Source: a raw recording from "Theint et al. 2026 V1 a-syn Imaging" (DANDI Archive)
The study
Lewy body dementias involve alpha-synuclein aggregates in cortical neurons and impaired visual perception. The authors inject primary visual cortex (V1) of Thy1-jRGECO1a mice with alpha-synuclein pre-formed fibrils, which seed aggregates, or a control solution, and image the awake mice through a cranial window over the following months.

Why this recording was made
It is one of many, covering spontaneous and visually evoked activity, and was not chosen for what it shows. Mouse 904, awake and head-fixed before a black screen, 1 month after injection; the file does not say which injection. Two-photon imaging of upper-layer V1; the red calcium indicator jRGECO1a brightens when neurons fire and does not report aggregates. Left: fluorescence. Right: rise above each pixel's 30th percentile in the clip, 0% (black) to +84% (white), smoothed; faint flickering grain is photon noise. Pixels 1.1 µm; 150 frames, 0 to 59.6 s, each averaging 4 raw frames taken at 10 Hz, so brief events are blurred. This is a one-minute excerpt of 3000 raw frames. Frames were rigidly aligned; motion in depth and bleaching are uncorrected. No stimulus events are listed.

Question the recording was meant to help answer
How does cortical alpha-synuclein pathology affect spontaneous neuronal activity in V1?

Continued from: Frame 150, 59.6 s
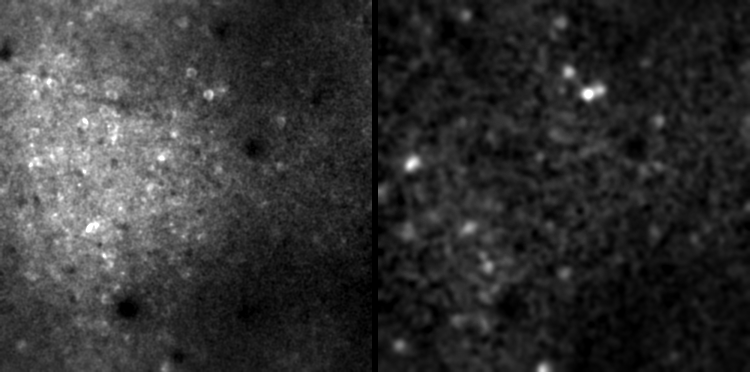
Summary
Upper-layer V1 showed sparse, rotating spontaneous activity for the whole minute, punctuated by brief broader events. When a neuron spikes, calcium enters through voltage-gated channels and brightens jRGECO1a, then is cleared with a half-decay of about 0.1 to 0.2 s in V1 of Thy1-jRGECO1a mice (PMC6181368). Most somata sat near baseline while about six were active in a typical frame, often for only one or two frames. Many signals faded more slowly than the indicator should, so firing probably tapered off.

Larger groups appeared at 6.8 to 7.2, 12.0, 24.0, 57.2 and 59.6 s. The largest, at 51.6 s, had more than twenty active somata. Those that ended within the clip wound down in about a second; the last was still growing. One ringed neuron fired repeatedly, with peaks at 6.4, 20.0, 34.4 and 37.6 s and silence between bursts.

Neuropil, which pools signals from dendrites and axons, swung from about 10% below to 13% above its usual level, highest at 51.6 and 59.6 s and lowest at 46.0 and 48.8 s. The swings were shared across the field and were weaker in two of the small dark vessels, so labelled tissue rather than illumination probably caused them. Fine structure stayed sharp in the lows. The clearest brain movement was the blur at 52.8 to 53.2 s. There was no clear lasting trend, although the two highest neuropil levels came in the last ten seconds.

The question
This movie does not answer how alpha-synuclein pathology affects spontaneous activity. The injection is unknown, jRGECO1a does not report aggregates, and there is no control or pre-injection recording to compare. In another model, somatosensory cortex nine months after a striatal fibril injection showed more spontaneous activity and more synchrony (PMC8643497), but that is a different area and a much later time.

The movie does describe the activity itself. Firing is sparse at 31.6 and 33.2 s, scattered at 13.2 and 48.4 s, locally grouped at 12.0 and 51.2 s, and broad at 51.6 s. No event became a sustained, field-wide discharge, and the low at 31.6 s was followed by firing at 32.0 s. That argues against gross seizure-like activity or lasting silence in this minute. Three other one-month spontaneous recordings, one from this mouse, have similarly few active somata and similar background swings, but their injections are also unlisted. Moderate changes in rate or synchrony cannot be excluded, so these frames fit either seeded or control cortex.

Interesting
Activity is unevenly shared. The ringed neuron fired in many separate episodes, while most detected cells had one clear event or none. This could reflect higher excitability or stronger input, or simply better focus or indicator expression. I am fairly sure of the repeats, but not of the cause. Tracking the same cells across days with depth correction would test whether the bias persists, and later aggregate staining could test a link to pathology.

Neuropil and somatic activity are linked, but loosely. Across the clip the background tends to be higher when more somata are active, most clearly at 51.6 s, yet haze spreads at 28.4 and 42.8 s with few strong somata, and about six stand out against a low background at 48.4 s. In mouse V1, neuropil fluctuations are coherent over at least 200 µm, more so than pairs of cells (PMC5519560), which fits shared input. Running alone may not explain the somatic groups, since excitatory V1 neurons were largely unresponsive to locomotion in darkness (PMC5030095). My confidence in shared drive is moderate. A calcium-independent reference fluorophore with pupil and running measurements would test it.

Neighbours join in staggered groups, as at 48.0 to 48.4 and 50.0 to 51.6 s. Local excitation or shared input could explain this, as could chance. My confidence is low. Unaveraged data with shuffle tests, then single-cell photostimulation, would distinguish them.

